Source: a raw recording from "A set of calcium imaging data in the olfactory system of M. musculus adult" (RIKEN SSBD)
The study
Two-photon GCaMP imaging in living adult mice of olfactory sensory neurons and of mitral/tufted cell dendrites in olfactory bulb glomeruli, during controlled nasal airflow and odor presentation. Airflow rate, odor, dilution and periodic versus continuous airflow are varied across the collection.

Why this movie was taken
It is one trial of a concentration series in a tracheotomized mouse, with artificial sniffing at one cycle per 0.6 s (inferred). The calcium indicator is GCaMP3; the cells are taken to be mitral/tufted dendrites in glomeruli (inferred). The odor, acetophenone 1:8100, is inferred from the file label. Stimulus times are not recorded; onset at about 55 s is inferred from sampled trials of the series. Both panels show the same 477 x 24 µm strip, 0.66 µm per pixel. Top: fluorescence in gray, fixed contrast. Bottom: dF/F against the mean of 48-53 s, blurred: black no change, red +30%, yellow +80%, white +150% or more, blue -25%, cyan -50%. The 211 frames are 0.104 s apart, each the mean of 3 scans, covering 48.0-69.9 s of a 73 s recording. Motion and bleaching are not corrected; strong changes can clip.

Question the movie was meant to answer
Does fluorescence in this strip change around odor presentation at this dilution, where, when, and with any relation to the sniff cycle?

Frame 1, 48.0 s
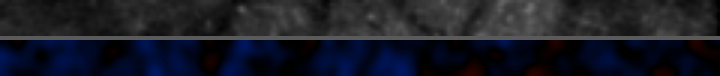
The strip probably crosses several glomeruli of the olfactory bulb, where the axons of sensory neurons expressing the same odorant receptor converge and release glutamate onto the apical dendritic tufts of mitral and tufted cells. GCaMP3, taken to be in those tufts, brightens when synaptic input and spikes let calcium in. Periglomerular and short-axon cells shape this drive by inhibition, so a glomerulus can be excited, suppressed or unmoved by an odor. Because the mouse breathes through its trachea, nasal airflow is set by the artificial sniff, about one every 0.6 s. Airflow alone can also pace the bulb, since many sensory neurons are mechanosensitive in other work. The trial asks which glomeruli dilute acetophenone recruits, and whether their calcium follows each sniff.

The dendrites are now at rest, about 7 s before the inferred odor onset. Patches of brighter neuropil separated by darker gaps, strongest right of centre, suggest individual glomeruli, though resting brightness also depends on indicator expression and focus. Most of the strip lies slightly below its 48-53 s mean, with a few weak spots above it. That could be a low phase of sniff-driven activity or simply noise or slight motion; one frame cannot tell.

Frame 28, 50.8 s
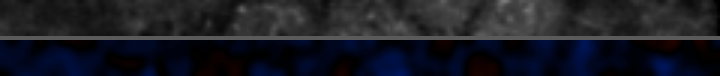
The glomeruli remain in their pre-odor resting state, but their weak calcium fluctuation already has a beat. Tufts at both ends of the strip rise and fall by about 5% around the mean, cresting together near 48.2, 48.8, 49.4, 50.0 and 50.6 s, one cycle per inferred 0.6 s sniff; the slight dip now is the next trough. The patch just left of centre swings too, less regularly, whereas the dim neuropil between the centre and the bright patch barely moves. No glomerulus rises and stays up.

Airflow-evoked sensory input is the simplest cause, since rhythmic airflow without odor paces sensory neurons, at least partly by mechanosensation, in other work [PMC7378796]. The unequal swing in neighbouring patches suits differing input better than one strip-wide artefact. Sideways shifts of the tissue are usually under 0.1 µm, too small to produce it, though a small focus shift with each cycle is not excluded. GCaMP3 decays over a few hundred milliseconds in other work, so it probably blunts a rhythm this fast. Any odor response must exceed these swings.

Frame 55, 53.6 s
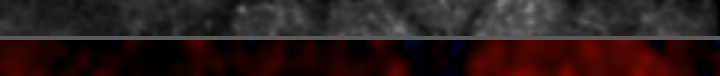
Tufts right of centre are cresting with the 0.6 s beat, slightly more strongly than before. The bright patch and the dimmer neuropil beyond it were near baseline at 53.2 s; now both are up by roughly 10%, over about 130 µm. This is not an isolated event: the far-right neuropil also reached about 9% at 52.4 and 53.0 s, after crests of 3-6% earlier, and sank to or below baseline between. The bright patch took part at 52.4 s and now, but hardly at 53.0 s. The rise stops sharply at the dark gap on the left, and the patch across that gap stays at baseline.

A border that follows anatomy, and crests one sniff apart, favour airflow-evoked input to particular glomeruli, with a cycle-by-cycle focus shift the main rival. The span could be one large glomerulus or two neighbours; the bright patch skipping a beat that its neighbour kept favours two. Odor is an unlikely cause, because the beat was there from the start and precedes the inferred 55 s onset.

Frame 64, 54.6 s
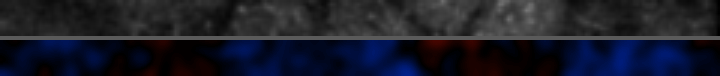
The glomeruli are at a trough of their resting rhythm, and no odor response has begun. The crest right of centre at 53.6 s had largely gone by 53.8 s, returned weakly at 54.2 s, and the far right is now about 8% below its mean. The far-left neuropil crested near 54.3 s and had lost its rise by 54.5 s. Both ends therefore keep the 0.6 s beat, cresting within about 0.1 s of each other, as shared airflow drive would produce.

A swing this brief looks quick for GCaMP3, so a small focus change with each pulse of air or breath could still contribute; sideways motion remains too small to matter. The bright patch and the neuropil on its left stay near or just above baseline while the rest dips, so the trough is not uniform. That dip is part of the cycle and should not be called inhibition.

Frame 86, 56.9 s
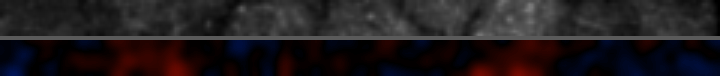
A single glomerulus, the patch just left of centre, has produced the clearest calcium transient so far, on one beat of the resting rhythm. Its dendrites were about 5% below baseline at 55.7 s, rose to about 13% above it at 56.0-56.1 s, nearly 20% in places, and were almost back by 56.3 s. A second, smaller crest of about 7% followed at 56.6 s, one sniff later. The larger rise filled this patch, about 55 µm wide, and stopped at the dark gaps on both sides while the neighbour toward the centre stayed slightly low. That confinement favours stronger glomerular input over motion.

The strip's ends and the neuropil farther left crested at the same times, so this was probably an airflow-paced beat that one glomerulus amplified. It comes about 1 s after the inferred odor onset, so weak acetophenone drive is possible, but the smaller second crest and the return to baseline argue against steady odor input. The bright patch right of centre and the unit farthest left are now up by about 6% while the ends of the strip dip; later frames must show whether either lasts.

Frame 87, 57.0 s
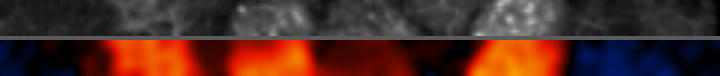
Three glomeruli have switched on together, the first change well above the resting fluctuation. The bright patch right of centre, the patch just left of centre and a third farther left, each about 55-60 µm wide, jumped to roughly 40-50% above baseline within one 0.1 s frame. Neuropil between them rose little or not at all, and the far right stayed slightly low, so motion is an unlikely cause.

This pattern suits acetophenone reaching several receptor types in one inhalation: their sensory axons release glutamate in near synchrony, and mitral/tufted tufts fill with calcium. The rise starts just as the next crest of the resting rhythm is due, as entry on an inhalation would predict. Odor probably arrived near 57 s, about 2 s after the inferred onset, which makes the 56.1 s burst more likely spontaneous or airflow-evoked. The outer two patches were already slightly up at 56.9 s, possibly an earlier start. The far-right dip is no clear sign of inhibition, being weak and partly present before. The bright patch now rises without the dimmer neuropil beyond it, so the 53.6 s span was probably not one glomerulus.

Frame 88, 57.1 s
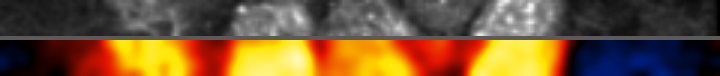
The acetophenone response is deepening and spreading: two more presumed glomeruli have joined the first three. Tufts just left of centre now exceed 100% above baseline, and the other two early units reach roughly 80-100%, so calcium is still entering faster than it is cleared. The central patch, only about 10% up one frame ago, has jumped to roughly 60-80%. The wedge of neuropil between it and the bright patch has risen from near baseline to about 30-40%.

This staggered recruitment, about 0.1 s apart, probably reflects sensory neurons with lower odor sensitivity reaching threshold later in the same inhalation. Slower external tufted cell relay, or GCaMP3 under-reporting weak early activity, could also explain it. Some of the rise in the gaps is probably blur or out-of-focus light from active neighbours. The far right stays about 7% below baseline beside a strongly active glomerulus, so the response is selective. Its resting rhythm should be climbing toward a crest by now, so the continued dip hints at suppression, though one missed beat is too little to establish it.

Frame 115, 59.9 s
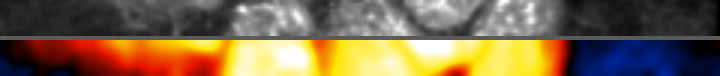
The acetophenone response has become sustained, and it is paced by the sniff. The bright patch right of centre fills to about 140% above baseline and empties to 90-100% on every cycle, cresting near 57.7, 58.3, 58.8 and 59.5 s; it is just leaving another trough. The central unit and the wedge between them cycle too, with crests that reach the display ceiling and come about 0.1 s after those of the bright patch. That lag repeats the order of recruitment at 57.0-57.1 s, so each glomerulus appears to keep its own delay within the sniff. Odor-driven input on each inhalation, partly cleared before the next, would produce this.

Slower time courses differ between units. Tufts just left of centre stayed clipped from 57.4 s to about 59 s. The farthest-left unit peaked near 57.7 s and has fallen to about a third of that, probably through sensory adaptation, presynaptic inhibition or periglomerular feedback. The wedge's sharply outlined, rounded neuropil shows that it is a glomerulus of its own, so blur explains little of its rise. The far right has averaged about 6% below baseline since onset, and its resting rhythm has nearly flattened. That sustained loss points to suppression, either lateral inhibition or reduced sensory input; in other work, suppressed tufts nearly always received less glutamate too [PMC8059884].

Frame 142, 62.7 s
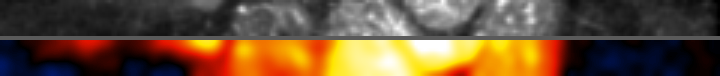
The acetophenone response continues to beat with the sniff while the glomeruli lose drive at different rates. Tufts in the bright patch right of centre crest near 60.1, 60.6, 61.2, 61.9 and 62.5 s, but each crest is lower, from about 120% to 90% above baseline, and the troughs sink from about 90% to 55%. Tufts just left of centre follow the same beat and decline faster, from crests near 145% to about 75%. The joint falls, such as the one from 61.9 to 62.3 s, are therefore ordinary troughs, each followed by refilling, so odor is probably still arriving. Adaptation of sensory neurons or feedback inhibition can explain the shrinking crests.

The central unit and the wedge resist this decline: their crests still reach about 125-140%, although their troughs deepen. The far-left unit has nearly finished fading, through smaller and smaller beats, from about 50% to 6%. Late recruitment therefore did not mean brief or weak drive, which weakens my idea that it reflected low sensitivity. A small patch beside the left-of-centre glomerulus stays near 65%, probably the edge of another unit. The far right remains 2-10% below baseline throughout, which strengthens the case for suppression.

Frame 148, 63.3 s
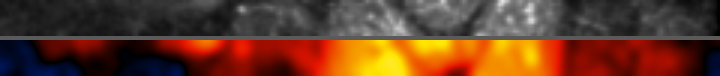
The acetophenone drive is failing unit by unit, so odor is probably leaving about 6 s after it arrived. On the inhalation near 63.1 s the bright patch right of centre still refilled fully, from about 45% to 85% above baseline. The central unit regained only about 13%, against 40% one cycle earlier, while the wedge and the tufts just left of centre merely paused in their decline. The wedge has now fallen to about 65% and the left-of-centre tufts to about 20%. Loss of sensory drive, with calcium and GCaMP3 clearing, fits this better than adaptation alone.

The far right changed in the opposite direction at the same time. Its tufts left their suppressed level of about 7% below baseline at 62.9 s, reached about 24% above it by 63.2 s, well over any pre-odor crest, and are starting to fall. Release from suppression, with airflow-driven input returning or rebounding on this inhalation, would explain the timing. Residual odor could also excite these tufts. A fine process there stands out as its surroundings brighten.

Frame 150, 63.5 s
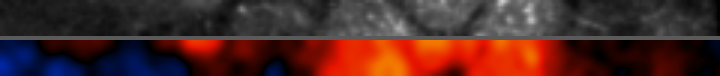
The glomeruli are losing calcium together, as expected if little new excitatory drive arrives and calcium pumps and GCaMP3 unbinding dominate. The central unit and the wedge fall from roughly 65-70% above baseline to about 40%, and the bright patch from about 60% to 37%, steadily over 0.2 s. That pace suits GCaMP3 decay, and all three remain well above rest. Tufts just left of centre are nearly back to baseline; the small patch beside them keeps about 30%.

The far right drops from about 17% to 5% above baseline, ending a rise and fall that took one sniff. Its crest at 63.2 s and this trough fall where the pre-odor rhythm would place them, so the airflow beat has probably resumed there after being flattened during the odor. The far-left neuropil darkens slightly further in the same trough. That dip is too diffuse to call inhibition.

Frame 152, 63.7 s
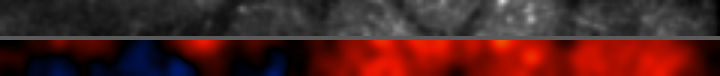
The far-right tufts have brightened a second time while the recruited glomeruli keep losing calcium. Far-right neuropil climbs from about 5% to roughly 24% above baseline in 0.2 s, about one sniff after its 63.2 s peak. Over the same 0.2 s, the central unit, the wedge and the bright patch fall together from about 40% to 25%. They have missed the refill that each earlier inhalation brought, so odor-driven input has now largely ended there.

The bright patch rose along with the far right at 63.1-63.2 s; this time it falls while its neighbour rises. That split makes local input more likely than a focus shift. Airflow-evoked input on each inhalation would fit, stronger than before odor because inhibition from active neighbours has lifted, which is a guess. Late odor input to receptors in the far right is also possible. The far-left edge recovers from its dip in step, as it did before odor.

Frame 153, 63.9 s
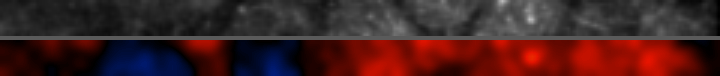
The glomerulus just left of centre is slipping below rest while the later-recruited ones are still clearing calcium. Its tufts, near baseline at 63.5 s, now average about 4% below it, and the dip in the far-left unit has broadened to about 5%. Both had responded early, so lingering periglomerular inhibition or after-hyperpolarization could follow the odor drive. But the dip is no larger than the pre-odor swing, so it needs to last before it counts as suppression.

The central unit and wedge ease from about 25% to 17-20% above baseline, and the small patch beside the left-of-centre tufts fades too, with no sign of renewed excitation.

Far-right tufts instead hold just over 20%, near the crest of their cycle. Keeping their calcium while others lose it supports local, airflow-paced input there.

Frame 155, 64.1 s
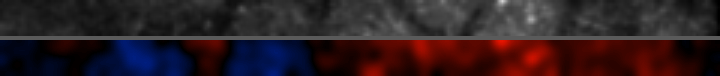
The far-right tufts are completing a second airflow cycle, dropping from about 21% above baseline to 8% in 0.2 s. Neuropil at the far-left edge slips from about 4% above rest to slightly below it over the same 0.2 s. The two ends moved together in this way before odor, so shared airflow-paced input remains the simplest reading, with a small focus change in each cycle the rival.

The central unit and the wedge drift down to about 7-15%, a slow tail suited to residual calcium and GCaMP3 clearing. The bright patch keeps about 15%, mainly around its brightest processes.

The dip in tufts just left of centre and in the far-left unit has persisted and deepened slightly to 7-8% below rest, about 10% in places. Its confinement to two early responders makes post-odor suppression somewhat likelier, though drift is not excluded.

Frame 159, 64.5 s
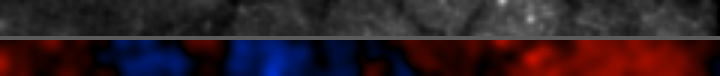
The far-right tufts have brightened a third time since odor, from about 8% above baseline at 64.2 s to 20% at 64.4 s, and are starting to ease. Peaks near 63.2, 63.8 and 64.4 s keep the 0.6 s beat seen before odor. Far-left neuropil also swings up, from about 4% below rest to 6% above. The units between, which beat strongly during the odor, now hardly follow. Shared airflow drive to tufts that acetophenone did not recruit would fit, with the recruited glomeruli temporarily unresponsive to it. A focus shift with each cycle should move neighbouring patches alike, so it fits less well.

The central unit has finished clearing its calcium, settling at or slightly below rest, and the wedge is within about 10% of it. The bright patch keeps some excess around its brightest processes. Tufts just left of centre remain about 10% low, so their dip has now lasted over 0.5 s, close to a full sniff and longer than the low phase of the beat; post-odor suppression or slow drift remains possible.

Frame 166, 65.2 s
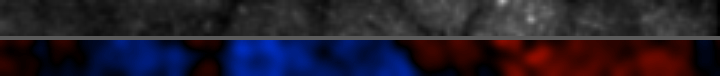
The far-right tufts complete a fourth calcium cycle since odor, falling to about 5% above baseline by 64.7 s, climbing to nearly 20% by 65.0 s and falling again now. Peaks near 63.2, 63.8, 64.4 and 65.0 s fall on the same 0.6 s clock as the pre-odor crests, so the rhythm passed through the odor without losing step. Far-left neuropil swings almost together with it, from about 3% below rest to 8% above by 65.0-65.1 s. So regular a beat suits the machine-driven airflow better than the mouse's own tracheal breathing, and airflow-driven sensory input to both ends would explain it. Mechanical pulsation by the airflow itself is harder to exclude, although the glomeruli between barely swing.

Tufts just left of centre have sunk about 13% below rest and the central unit about 8%, so the undershoot is no longer confined to early responders. Lingering inhibition or after-hyperpolarization following strong activation could cause it. Bleaching is less likely to do so, because other parts of the strip stay above baseline. The wedge and bright patch, also strongly recruited, stay slightly above rest, so undershoot does not simply follow response size.

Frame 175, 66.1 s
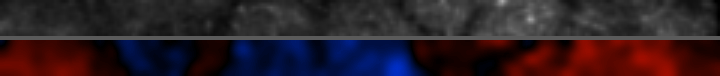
The weak airflow rhythm at both ends of the strip outlasts the acetophenone response. Far-right tufts fall to about 3% above baseline by 65.3 s, rise to 16% by 65.5 s, sink back by 65.8-65.9 s and have climbed to about 14% now. Successive crests are slowly shrinking, as release from suppression wears off or calcium left by it clears. Far-left neuropil swings in step, from about rest to 10% above.

Airflow-evoked sensory input that needs no odor is the best guess, because the beat preceded the odor and kept its timing. Mechanical pulsation remains a weaker rival: fine processes in the far right look equally distinct at crest and trough, and the recruited glomeruli do not pulse with it.

Tufts just left of centre have eased to about 6% below rest after a trough near 12%, in small steps close to the beat, while the central unit stays about 10% low. Its deepest dip now lies at the border with the wedge, where slight drift across a dark gap would dim the signal, so not all of the undershoot need be inhibition.

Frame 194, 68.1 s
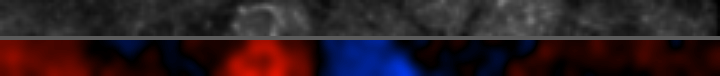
The tufts just left of centre have switched from post-odor undershoot to a new calcium rise of their own, and it builds in steps. They average about 9% below rest at 66.5 s, near baseline at 66.8-67.2 s, up 10% at 67.5 s, then 16% at 67.8 s and 18% now, with more along the curved rim. Each step is spaced roughly one sniff from the last and is followed by a pause or slight sag, so input on each sniff probably adds calcium faster than it clears. The central unit beside it stays about 13% low. Rebound as inhibition lifts, or external tufted bursting paced by airflow, would fit; this unit also gave the largest resting beat, at 56.1 s. Returning odor is less likely, since the other responders stay quiet. The rim is clearer too, so a local focus change may add to it. The recovery argues against bleaching as the cause of this unit's undershoot.

The far-left and far-right tufts still swing together every 0.6 s, but the far-right crests have shrunk below 10%, back to their size before odor.

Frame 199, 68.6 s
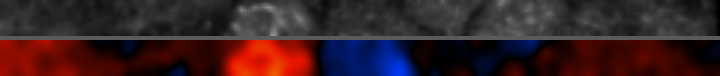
The tufts just left of centre are still gaining calcium, so their late rise is continuing. After pausing at 17-18% above baseline through 68.2 s, they climb to about 30% by 68.5 s and level off. The whole unit takes part, and its rim looks equally sharp throughout, which weakens the local focus change I raised at 68.1 s. Renewed excitation confined to this glomerulus, whether rebound or external tufted bursting, remains my guess. This is the latest in a run of steps spaced close to the sniff, so accumulation over successive sniffs is becoming the better reading.

The far-left and far-right tufts complete another joint swing, reaching a trough at 68.3 s and recovering to about 15% and 8% above baseline by 68.6 s. The left-of-centre unit was already rising at their trough, so whatever moves the ends does not by itself explain its gain.

The central unit stays about 12% low, still deepest at its border with the wedge, leaving suppression and drift unresolved.

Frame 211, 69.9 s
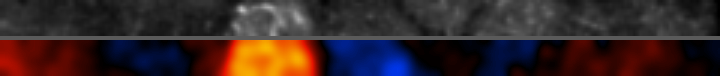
The tufts just left of centre have accumulated more calcium, and they alone have returned to a strong signal about 7 s after probable odor offset. They stay near 30% above baseline at 68.9 s, climb through about 45% at 69.1 s to 55-60% by 69.4 s, then level off. The whole glomerulus fills while both neighbours stay out, and its rim keeps its shape, so renewed excitation here is now much likelier than a focus change. Rebound or external tufted bursting remains a guess.

Its steps since 66.5 s have come roughly one sniff apart, the last two ending near 68.5 and 69.4 s, so accumulation over successive sniffs is reasonably supported. The ends crest again at 69.8 s without a matching step, so drive and clearance may have come into balance.

Those ends keep their weak 0.6 s rhythm, with troughs near 69.0 and 69.5 s, still on the pre-odor clock; airflow-driven input remains the likeliest cause. The central unit remains about 12% low, its undershoot unrecovered as the movie ends.

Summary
In the olfactory bulb, sensory axons carrying one receptor type converge on a glomerulus and excite mitral/tufted tufts; local interneurons then shape that drive. GCaMP3, presumably in these tufts, reports the calcium that enters. From 48 to 56.9 s tufts at both ends of the strip beat by about 5% every 0.6 s, and one glomerulus left of centre gave a larger beat of about 13% at 56.1 s. At 57.0 s three presumed glomeruli rose together to 40-50% above baseline; the central unit and the wedge joined at 57.1 s. All five then beat with the sniff for about 6 s: the bright patch swung between about 140% and 95% on each early cycle. The far-left unit faded early, while the central unit and wedge stayed high longest. The far right fell about 6% below baseline and nearly lost its rhythm, then rebounded to 24% as the odor response failed near 63 s. Calcium had largely cleared by 64.5 s, and some units sank about 10% below rest. The left-of-centre tufts rose again, alone and in steps, from about 66.5 s to nearly 60% at 69.4 s.

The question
Largely yes. Five presumed glomeruli brighten from 57.0-57.1 s, and excitation ends near 63 s, while the far right is suppressed over the same period. The 57.0 s frame shows the selective onset, 63.3 s the failing response and release of the far right, and 64.5 s the near return to rest. The relation to the sniff cycle is clear: the bright and central units oscillate at 0.60 s throughout the odor, and the central unit crests about 0.1 s after the bright patch. The ends beat at the same period before and after odor, in unbroken phase, which suits machine-driven airflow better than breathing. A trial at 1:300 shows the same strip recruited 1.8 s earlier, about three sniffs, with early units fading sooner and the far right falling by 15%. This dose dependence supports attribution to acetophenone, but stimulus times and airflow are unrecorded and each dilution is one trial.

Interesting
1. The far right was suppressed by odor and released within about 0.3 s as the drive failed. Lateral inhibition could do this. So could reduced sensory input: in other work, suppressed tufts nearly always received less glutamate [PMC8059884]. I am confident of the suppression, which deepened in the stronger trial, but not of its mechanism. Glutamate imaging on the same tufts would separate the two.

2. Each glomerulus kept its own delay in the sniff: units recruited first also crested first on later cycles, yet late units outlasted some early ones. Receptor affinity or circuit feedback could set timing and duration separately. I am confident of the bright-to-central lag, less so where clipping flattens the crests. Imaging sensory axons and tufts together across concentrations would test it.

3. The resting rhythm at the ends needs no odor, and probably reports airflow, perhaps through mechanosensation [PMC7378796]. It shrinks there during the odor and is lost afterwards from the central and bright units, which argues against simple pulsation. I am confident of the rhythm, less of its origin. Stopping or retiming nasal airflow, with a calcium-insensitive reference dye, would decide.

4. The left-of-centre tufts regained calcium alone after the odor, in steps close to the sniff. Rebound or external tufted bursting could do this. It did not recur in the 1:300 trial, so a link to odor is uncertain. Repeated odor and blank trials would test it.

